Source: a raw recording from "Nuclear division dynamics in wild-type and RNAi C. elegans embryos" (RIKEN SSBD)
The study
A collection of 3D time-lapse DIC recordings of early C. elegans embryos, either wild type or with one gene silenced by RNAi, made to measure nuclear division dynamics. No paper text accompanies this record.

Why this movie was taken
It is one recording of many, not chosen for what it shows, so it may be uneventful. One embryo is filmed after RNAi of cls-2 (R107.6), which encodes a CLASP-family microtubule-associated protein (general knowledge, not from the record). Imaging is label-free DIC: there is no fluorescent marker, and contrast reflects optical gradients in the specimen. The six panels (three across, two down) are six focal planes of the same embryo, 3.5 µm apart, in reading order, so a nucleus can pass from one panel to the next. Scale 0.158 µm per pixel. There are 180 frames, 40 s apart, from 0 to 119.3 min; time zero is the start of recording, and time since fertilisation is not recorded. Anterior is not marked. Each frame was shrunk and divided by its median brightness, so overall brightness changes are not informative. 19 frames are missing and black. How strongly the gene was silenced is not stated.

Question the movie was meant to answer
When and where do nuclei divide and move in this cls-2 RNAi embryo, and does this differ from wild type?

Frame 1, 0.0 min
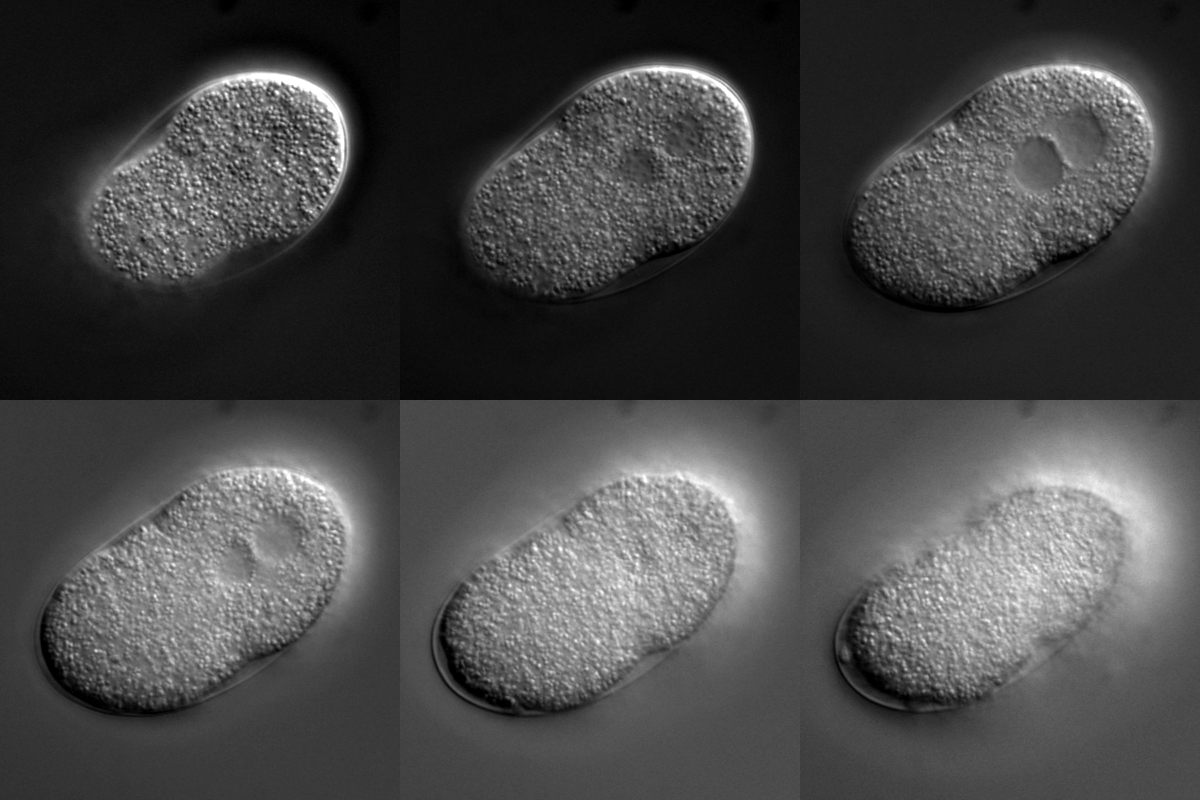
This is a one-cell C. elegans zygote inside its eggshell. DIC shows nuclei as smooth discs because they exclude the yolk granules that roughen the cytoplasm. Normally the maternal pronucleus travels along sperm-aster microtubules, using dynein, to meet the paternal one in the posterior half. The pair then centres and rotates, the envelopes break down, and a spindle pulled posteriorly divides the cell into a larger AB and a smaller P1.

CLS-2, a CLASP, promotes microtubule polymerisation. In other work it acts at kinetochores and in the central spindle, and strong depletion lets the poles pull apart early and chromosomes missegregate; meiosis can also fail. The experiment therefore tests whether the nuclei divide on time and into the right places.

Here the two pronuclei have just met or are about to, lying against each other in the middle planes near one end, which is probably posterior. The inner one is probably maternal. The cortex is still indented on both sides near mid-length, consistent with the pseudocleavage furrow driven by actomyosin contraction during polarisation. Both pronuclei are large and single, so I see no extra maternal nuclei that would suggest a severe meiotic defect, though DIC cannot count chromosomes. Spindle function has not yet been tested.

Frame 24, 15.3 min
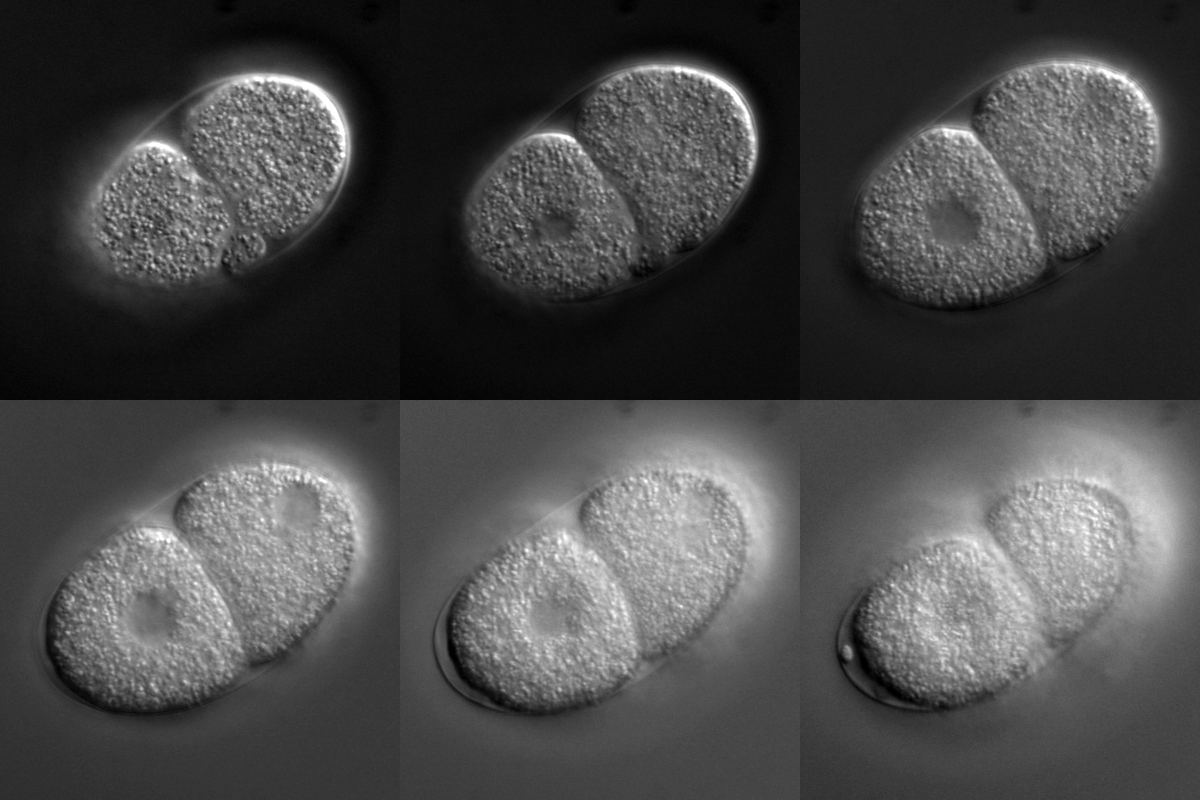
The zygote has completed mitosis and cytokinesis. By 2.7 min the joined pronuclei had moved from their meeting site, about two-thirds along the embryo, to slightly anterior of its middle, so centration still worked. By 5.3 min their envelopes had broken down and a granule-poor spindle region lay along the long axis. By 8 min furrows cut in from both sides, and by 10 min a complete boundary separated two cells.

The boundary lies at mid-length, and across all six planes the presumed AB cell occupies only about half of the area, rising from 40% in the shallowest plane to 56% in the deepest because the boundary is tilted. Wild-type AB is larger, about 62% of the mid-plane in one published embryo (PMC7972452). Spindle displacement towards the posterior, normally driven by stronger posterior cortical pulling, was therefore probably weak here. Poorer astral microtubules after CLASP loss could do this, but so could chance.

Nuclei then re-formed: a large central one in AB and a smaller, fainter one near the far end of presumed P1. A small body, probably a polar body, beside the opposite end supports this polarity. P1's eccentric nucleus fits some posterior pulling on its spindle pole.

A granular lobe at the cleft is probably a cytoplasmic bleb. I see no obvious micronuclei; chromosome segregation errors remain untested by DIC.

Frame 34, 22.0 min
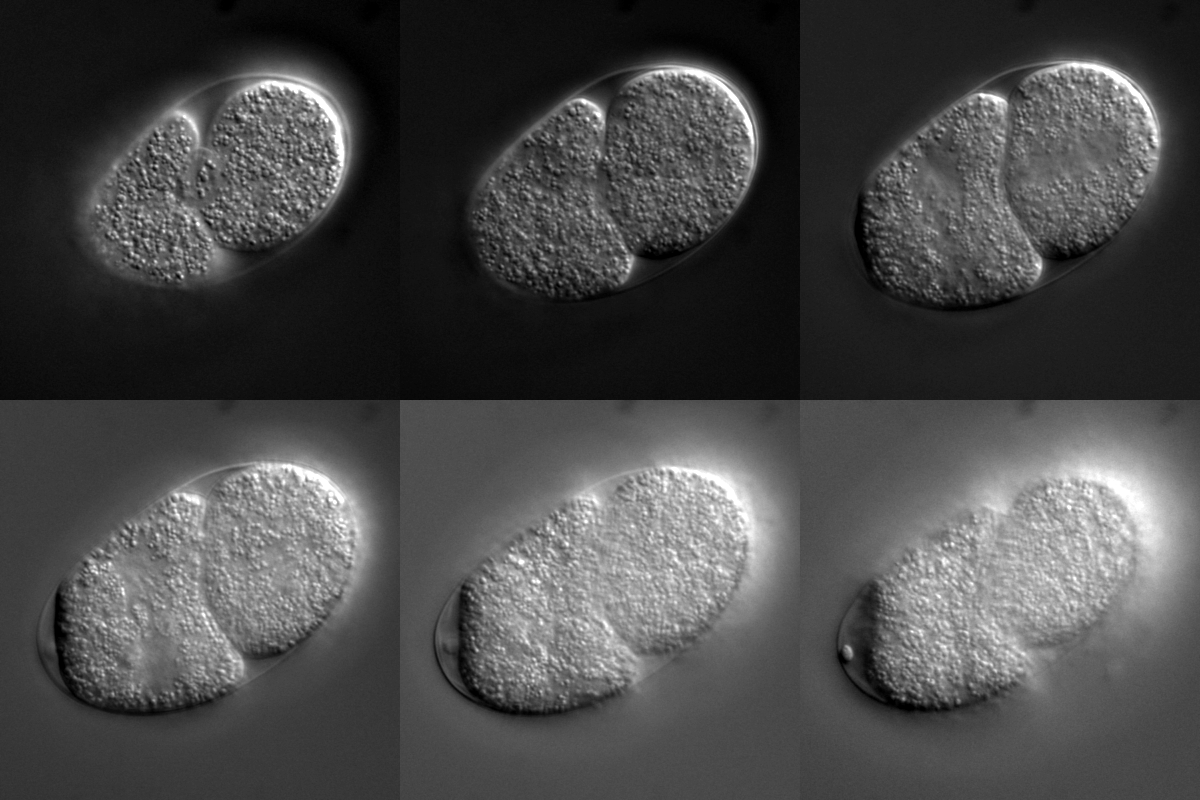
Both cells have gone through interphase and entered mitosis. From 15.3 to 18.7 min the presumed P1 nucleus swelled and moved about 8 µm from the far end to its cell's centre, ending as large as the AB nucleus. Its eccentric position was therefore temporary; nucleus–centrosome centring before division, usually driven by dynein on astral microtubules, evidently still works.

By 20.7 min both nuclei look smaller and less distinct, and by 22.0 min neither is recognisable, which fits envelope breakdown. The presumed AB cell has stretched across the embryo and curves around P1, with granule-poor areas that are probably aster centres or spindle. This suggests a transverse anaphase spindle pushing the cell outward, though a completed furrow is not visible. P1 remains round with a diffuse clear band, probably an earlier mitotic spindle whose axis is uncertain.

AB therefore appears ahead of P1, as in wild type, but the lag seems short. The granular lobe now lies between the cells, probably displaced by AB's stretching.

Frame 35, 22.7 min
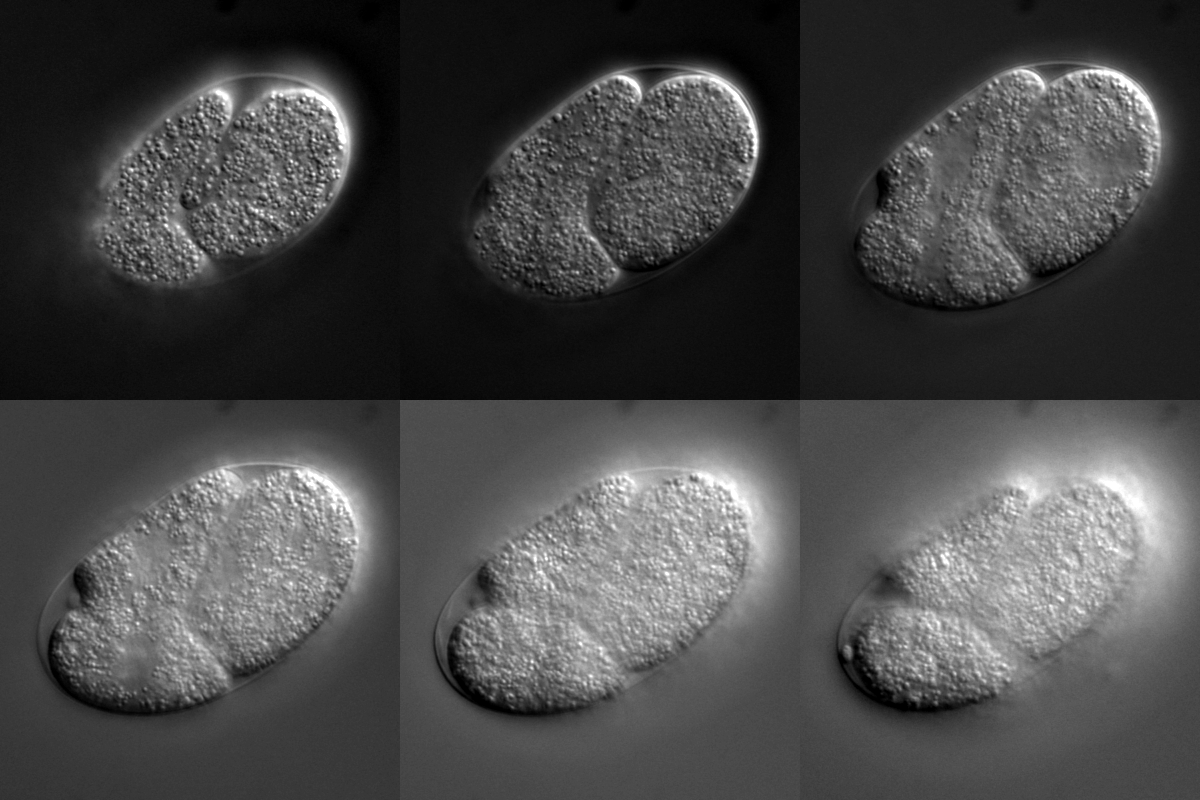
AB has begun cytokinesis: within 40 s a deep notch appeared in its free outer surface, midway between its two ends, visible in the middle and deeper planes. Anaphase spindle signals normally focus RhoA-driven actomyosin there. I see no matching notch on the side touching P1, so ingression is one-sided, as is common in wild-type AB. Granule-poor areas on either side of the furrow, centred in different planes, probably mark separated spindle poles and support a tilted anaphase spindle.

AB is also skewing. One end has slid along the shell toward the presumed posterior while the other has retreated slightly. In wild type this skew makes the leading daughter ABp and the other ABa, setting the dorsal–ventral axis.

P1 has changed from round to elongated roughly along the embryo's long axis, with a clear patch nearer its outer end. That suggests its spindle is now lengthening along this axis, though squeezing by AB could contribute. No P1 furrow is evident. Furrow onset does not test midzone strength or chromosome segregation.

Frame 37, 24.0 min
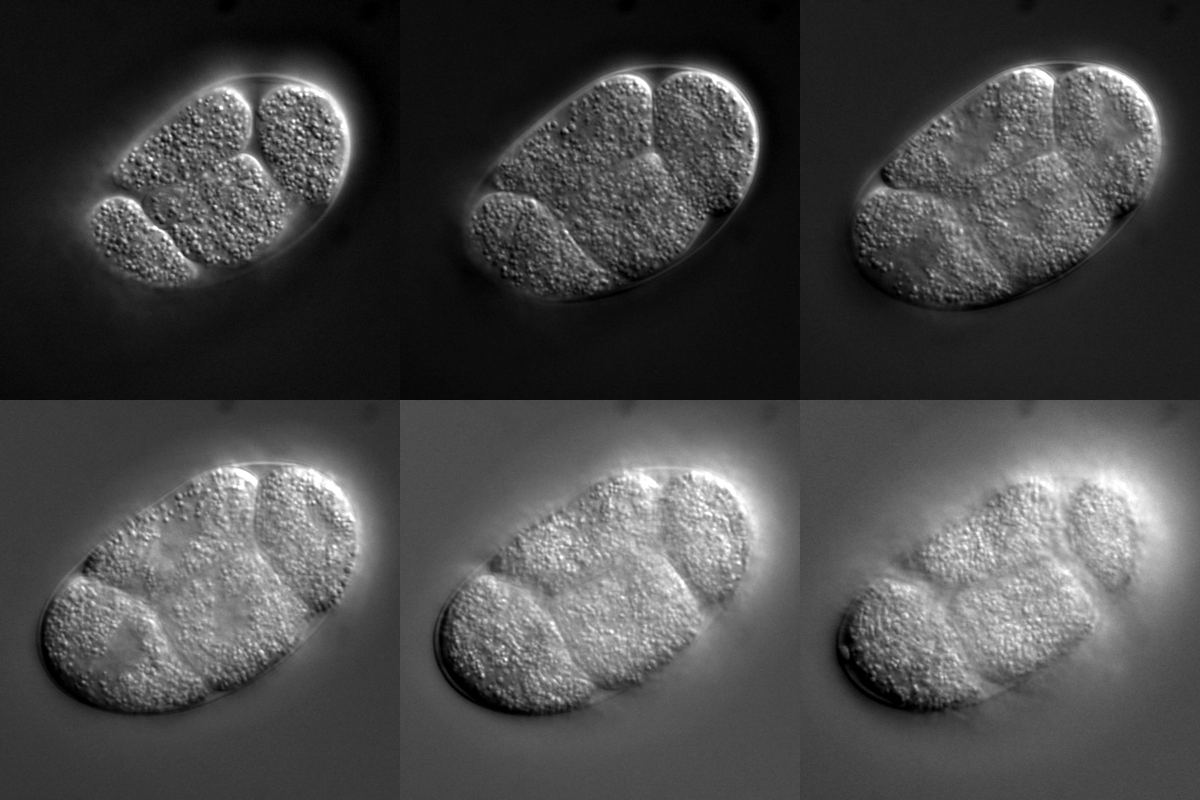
AB and P1 have both divided within 80 s, giving four cells. AB's furrow passed right across the cell, reaching the P1 contact first in the shallow and deep planes and by 24.0 min in the middle ones. P1 began a one-sided furrow by 23.3 min, beside AB's leading end, and a boundary spans it by 24.0 min.

The leading AB daughter, presumed ABp, lies along one side and touches the end cell, presumed P2, while presumed EMS lies opposite. AB's skew has thus produced the normal rhomboid arrangement; in wild type, ABp–P2 contact allows Notch signalling.

P1's furrow appeared only one frame after AB's, so the lag is under 80 s. In wild-type embryos recorded the same way it is roughly 2 to 2.7 min, so asynchrony is reduced here. The near-equal first cleavage is the likeliest reason: AB–P1 asynchrony falls as the two cells become closer in size (PMC7972452), because the smaller P1 is normally held longer by the replication checkpoint. One embryo cannot link this to CLS-2 loss.

Cytokinesis evidently still works here. Granule-poor patches in the daughters are probably centrosomal regions and re-forming nuclei; no crisp nuclear outlines are visible, so segregation remains untested.

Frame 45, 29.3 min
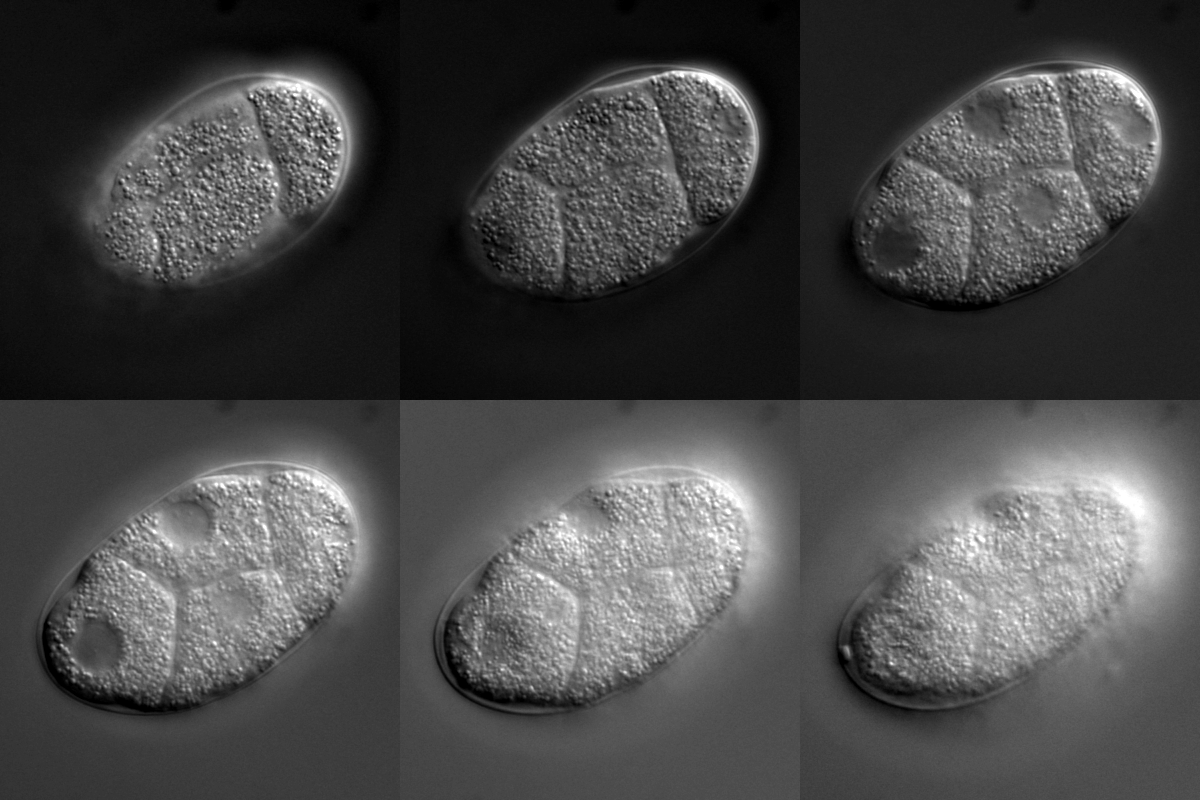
All four cells have left mitosis and are rebuilding their nuclei. The presumed ABa and ABp nuclei become recognisable from about 26 min and enlarge into smooth discs by 27.3 min. The P1 daughters follow: EMS has a clear nucleus by about 28.7 min, while the P2 nucleus is smaller and lies against the far end. Nuclear import and chromatin decondensation probably drive this growth. The earlier start of the AB daughters preserves the AB-before-P1 order. P2's off-centre nucleus repeats the transient position seen in P1, fitting a posteriorly pulled spindle.

The cells have also relaxed from mitotic rounding. Their curved borders have straightened, and the gap between EMS, P2 and the shell has closed, probably as cortical tension falls and cadherin contacts spread. ABp still touches P2.

Each cell appears to hold one main nucleus, so this division shows no gross segregation failure. Partial CLS-2 depletion could explain this, but DIC cannot exclude aneuploidy or tiny micronuclei.

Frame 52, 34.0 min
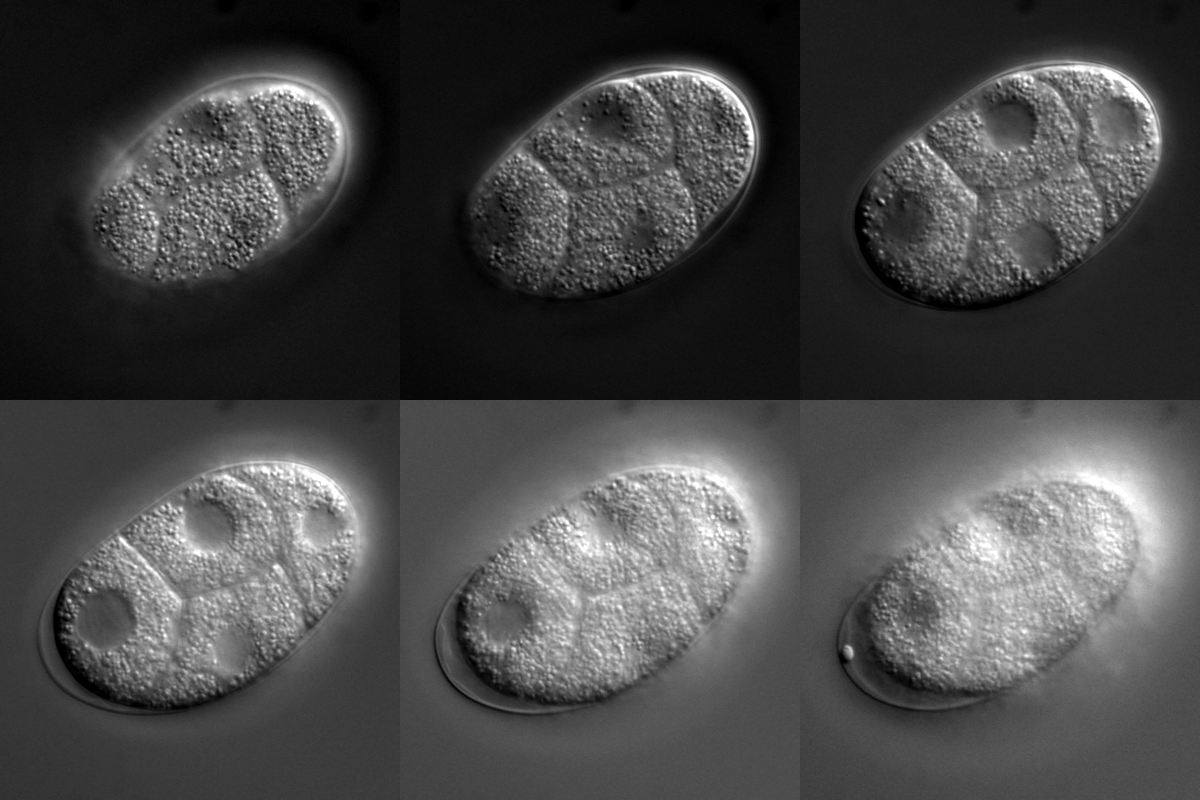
All four cells are in interphase or early prophase, enlarging and repositioning their nuclei for the next division. The presumed ABp nucleus leaves the outer surface and becomes more central, while the smaller P2 nucleus swells but stays towards the posterior end. The EMS nucleus instead moves away from the ABp border towards its free outer surface, mostly between 29.3 and 32 min, then stays near there. Dynein pulling on astral microtubules probably drives these movements, with cell-shape change perhaps contributing. Centrosomes are not resolved, so I cannot judge whether EMS is orienting its spindle in response to P2, as in wild type.

ABp now bulges into P2, curving their formerly straight border without breaking contact, perhaps through altered cortical tension. ABa retracts from the shell, exposing a gap beside the likely polar body, which supports that end as anterior.

No nuclear envelope has clearly broken down, and no extra nuclei are obvious, so the next test of chromosome segregation is still to come.

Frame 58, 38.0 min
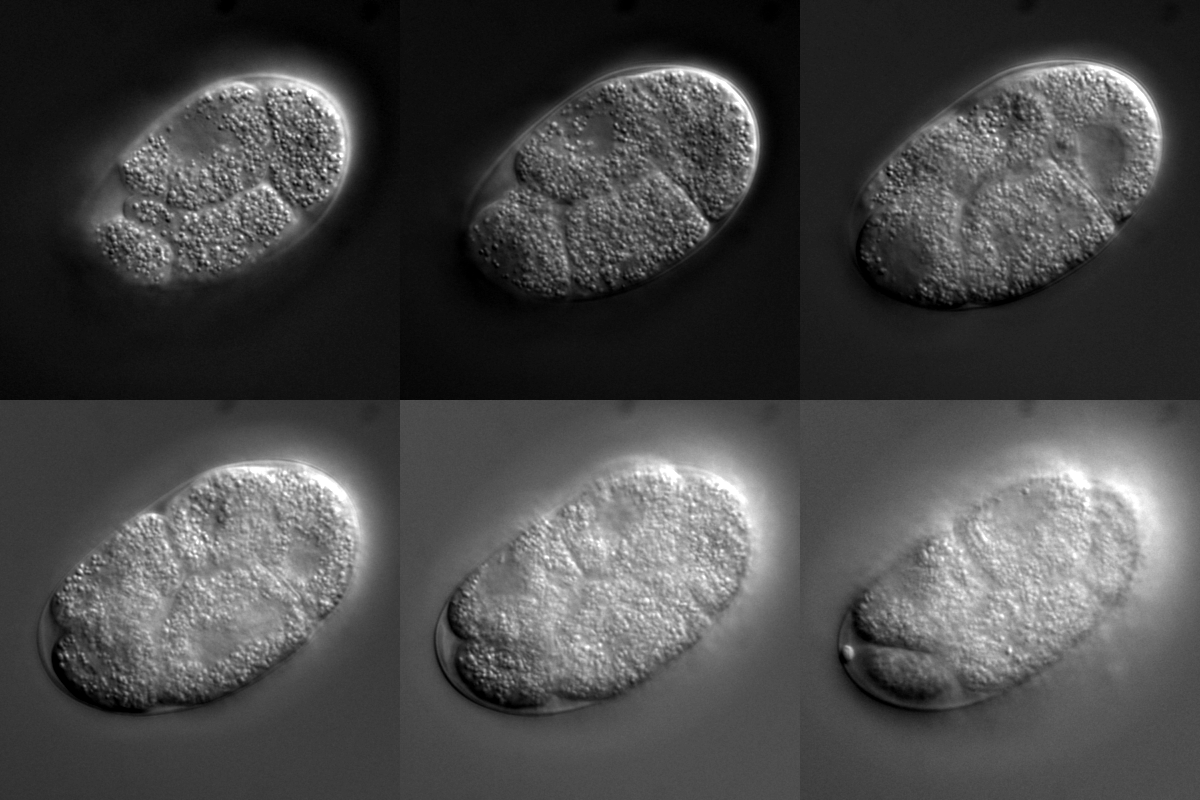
The AB daughters have entered their next mitosis together, and ABa is now cleaving. Their nuclei fade at 36.0 min and are unrecognisable as discs by 37.3 min, fitting envelope breakdown. ABp instead has separate granule-poor areas in the shallowest and deepest planes, probably two spindle poles, so its spindle lies largely across the embryo, the left–right direction in wild type. Its furrow would then lie nearly in the image plane, and I cannot confirm one. ABa's clear areas are also at different depths, and by 38.0 min a cleft cuts its anterior surface in the deeper planes. This tilt fits the wild-type chiral skew, provided the first panel is nearest the viewer.

EMS has lost its disc and holds a diffuse clear band roughly along the long axis, probably its spindle. P2 keeps its enlarged nucleus, which has moved inward. The AB daughters–EMS–P2 order is therefore preserved, with no sign here that cls-2 RNAi blocks spindle assembly; segregation remains unresolved.

